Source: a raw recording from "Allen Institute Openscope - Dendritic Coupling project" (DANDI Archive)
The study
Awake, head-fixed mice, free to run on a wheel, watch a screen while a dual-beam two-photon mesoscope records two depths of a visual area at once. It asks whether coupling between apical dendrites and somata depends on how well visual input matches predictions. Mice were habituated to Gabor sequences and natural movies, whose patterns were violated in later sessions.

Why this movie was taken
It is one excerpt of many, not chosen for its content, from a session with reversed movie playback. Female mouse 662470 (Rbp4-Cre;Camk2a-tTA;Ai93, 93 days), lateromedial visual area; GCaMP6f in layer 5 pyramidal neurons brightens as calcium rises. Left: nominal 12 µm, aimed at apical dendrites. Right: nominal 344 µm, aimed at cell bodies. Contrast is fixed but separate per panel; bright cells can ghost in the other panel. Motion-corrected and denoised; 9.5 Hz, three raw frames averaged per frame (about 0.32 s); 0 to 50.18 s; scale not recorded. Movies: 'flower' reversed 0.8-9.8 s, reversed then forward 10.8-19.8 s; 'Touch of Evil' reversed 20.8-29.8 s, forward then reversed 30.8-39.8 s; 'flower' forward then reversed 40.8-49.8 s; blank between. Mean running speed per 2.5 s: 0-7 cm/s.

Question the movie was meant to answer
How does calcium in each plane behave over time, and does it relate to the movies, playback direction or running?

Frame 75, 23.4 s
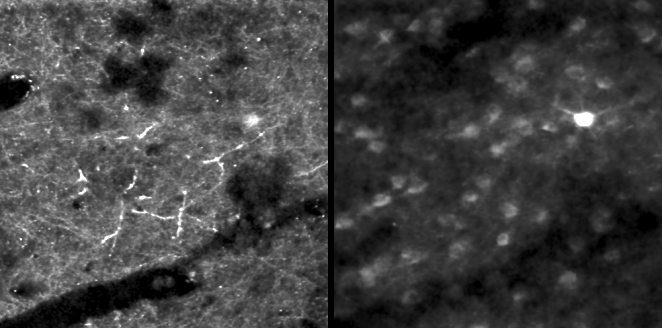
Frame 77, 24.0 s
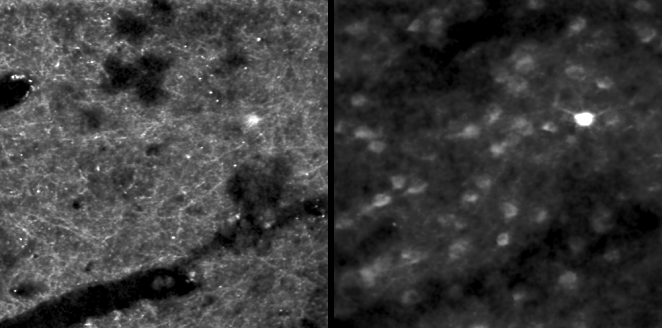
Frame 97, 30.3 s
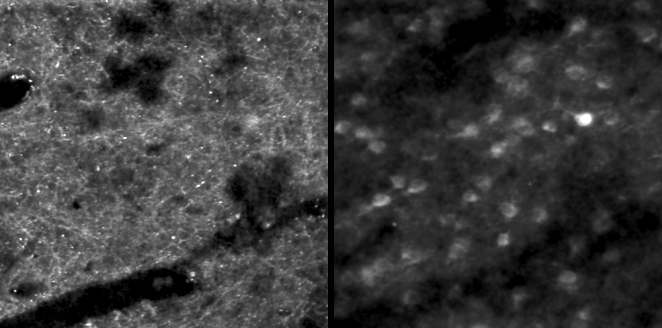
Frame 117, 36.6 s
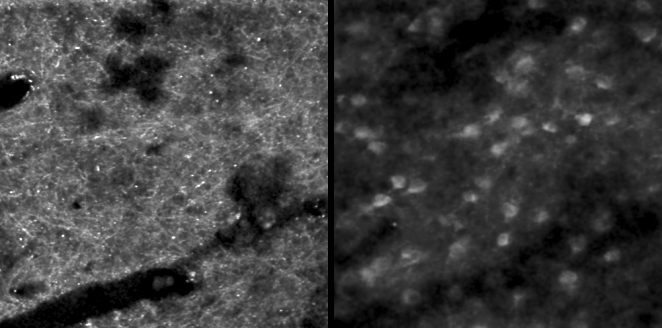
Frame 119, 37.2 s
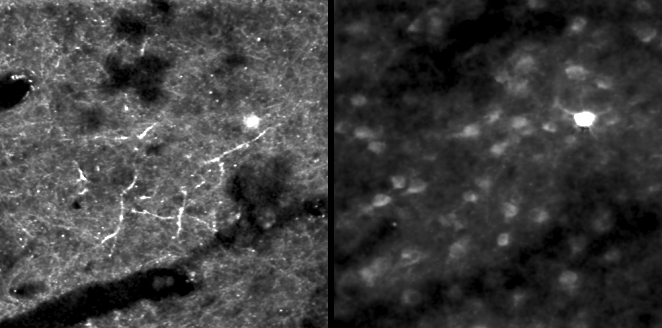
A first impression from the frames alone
Strong somatic bursts of one neuron engage its candidate tuft on some occasions and not on others. The same separated, forked branches light with the right-hand soma at 23.4, 37.2, 43.6 and 44.5 to 44.8 s, but stay dark during the strong burst at 29.4 to 30.0 s. The earlier notes estimate that the unclipped somatic ghost rose almost as much at 29.7 s as at 37.2 s, so burst size alone may not explain the difference. Known biology offers spike frequency, tuft-targeting inhibition and coincident apical input as gates. Which one acts here is unknown. The cell's dendritic identity is inferred, not traced.

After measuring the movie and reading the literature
A strong cell-body signal without its tuft
In an awake mouse, one deep cortical neuron had four strong calcium episodes; its outermost branches lit up with the cell body in three of them, but stayed dark in one, which was somewhat smaller at its peak.

Layer 5 pyramidal neurons send dendrites to the cortical surface, and when those tufts join the activity of the cell body is this dataset's question. The first reader saw one neuron whose candidate tuft lit with some bursts and not another. The pixels bear this out for one cell: of four strong episodes, three light the branches and one does not. Four further, smaller somatic events are also without tuft signal, which is ordinary.

What comes out against the reading: no test available here can identify the cause. Spike rate, inhibition and anatomy were not recorded, and there is one informative dark event.

Tuft signal reaches 616-689 in the lit episodes and 5 at 29.7 s, quiet SD about 24; the dark value cannot be told from shifted masks. Some branch frames defined the mask. Other dendrites are bright at 29.7 s and alignment and sharpness are ordinary, so focus loss is unlikely. Averaging three raw frames and denoising would not darken only these branches, but can hide spike rate, so bursts of different pattern may look alike at the soma. The clip is 480 of 37,409 raw frames, so frequency cannot be estimated.

The branches probably belong to this soma: correlation peaks there, 6 of 7 tuft rises coincide with somatic rises, and the pairing returns five days later. They were not traced.

The first reader's size comparison used a ghost that is itself clipped. Unclipped pixels put the dark event at 63-74% of the other peaks. Frames 118 and 75 have less somatic signal than frame 95 but bright tufts. They are rising frames of larger events, and the tuft at frame 95 lies about 2 SD below the fitted line, so a size threshold is weakened, not excluded.

Processes near the soma are also dim at frame 95 (65; 102-265 in most compared lit frames). I first took this as evidence against a tuft-only gate. Checked against the unclipped ghost, the shortfall is 1.8 SD near the soma and 1.0 SD farther out; held-out near processes correlate about equally with tuft (0.84) and soma (0.80); frames 74 and 138 are as dim with a lit tuft. It is a hint only. I favour lower-rate firing, or no global dendritic spike, at about 50%, with size and a tuft-only gate each near 20%.

The phenomenon is known: PMC6974354, opened, reports that about 40% of somatic events fade before the tuft, including relatively large ones. What remains is one size-compared example in another visual area. Unclipped traces over the whole session would decide.

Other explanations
1. Event size threshold, about 20%. For: dark event smallest of the four strong episodes. Against: f118 and f75 have less ghost than f95 yet strong tuft, but both are rising frames of larger events; on day 98 a weaker event (unclipped ghost 32-77, gain not matched) lit the mask to 90-112. Not excluded.

2. Tuft-only gate (tuft-targeting inhibition or missing apical input), about 20%. For: dark tuft with strong soma; PMC6974354 suggests active inhibition along the trunk for large uncoupled events. Against: perisomatic processes dim too, but within 1-2 SD of what somatic size predicts, so this is not ruled out.

3. Branches belong to another cell, about 5%. Against: checks.

4. Another subtree of this neuron lit in f95, about 3%. Segments (102,86), (140,283), (141,308), (256,271), (315,290) are dark in f75, f119, f139; two other somata brighten at f95 (pictures), the simpler owners. Untraced.

5. Focus, motion or denoising, about 2%. Against: a check, other dendrites bright at f95.

6. Playback or running. Speeds: dark 5 cm/s; lit 2, 4 and 5 (record). Dark event straddles the end of reversed 'Touch of Evil'; a lit one (23.4 s) is in the same showing. Untestable with four episodes.

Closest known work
Nearest: PMC6974354 (opened; passages and one long section). Same: V1 L5 neurons in awake mice, soma and dendrite calcium, about 40% of somatic events lost on the way to the tuft, mostly small; it also reports 'relatively large calcium transients in soma and proximal trunk that were not detected in the distal compartment'. Videos 1-2 show soma without trunk and trunk without tuft, by caption. No effect of vision or locomotion on coupling. Differs: GCaMP6s, V1, planes 170 um apart. Left as new: one size-compared example in LM with soma and surface tuft imaged together. That is an example, not a finding.

PMC5504123 (opened): L5B basal-dendrite calcium depends on high-frequency spikes. Differs: slice.

PMC13537764 (opened): frontal L5 ET cells; tufts and somata mostly in different sessions; discusses firing uncoupled from the tuft.

PMC10192216 (opened): compartments not paired in the passages read.

PMC3693071 (abstract only): critical spike frequency for dendritic calcium varies with cell type and area.

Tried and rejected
Clipped ghost as somatic size: rejected, 20-65 of 81 px saturated in most event frames. Claim that perisomatic processes follow the tuft (r 0.88) better than the soma (0.70): that comparison used the clipped ghost; with unclipped ghost it is 0.87 against 0.75, and 0.84 against 0.80 held out, so it is withdrawn as an argument. Claim that all seven tuft rises fall in somatic onsets: corrected to 6 of 7, one a frame early. Cross-talk as source of the perisomatic signal: tuft-plane signal at those pixels is small and does not track it, and far tuft pixels leak only 4-14 units into the deep plane. Influx from clipped ghost with assumed decay: not used. Day-98 ghost at the tuft-plane shift: wrong position, repeated. Automated pairing: recovered this cell, no secure second mismatch. Running speed of one lit episode corrected to 4 cm/s.

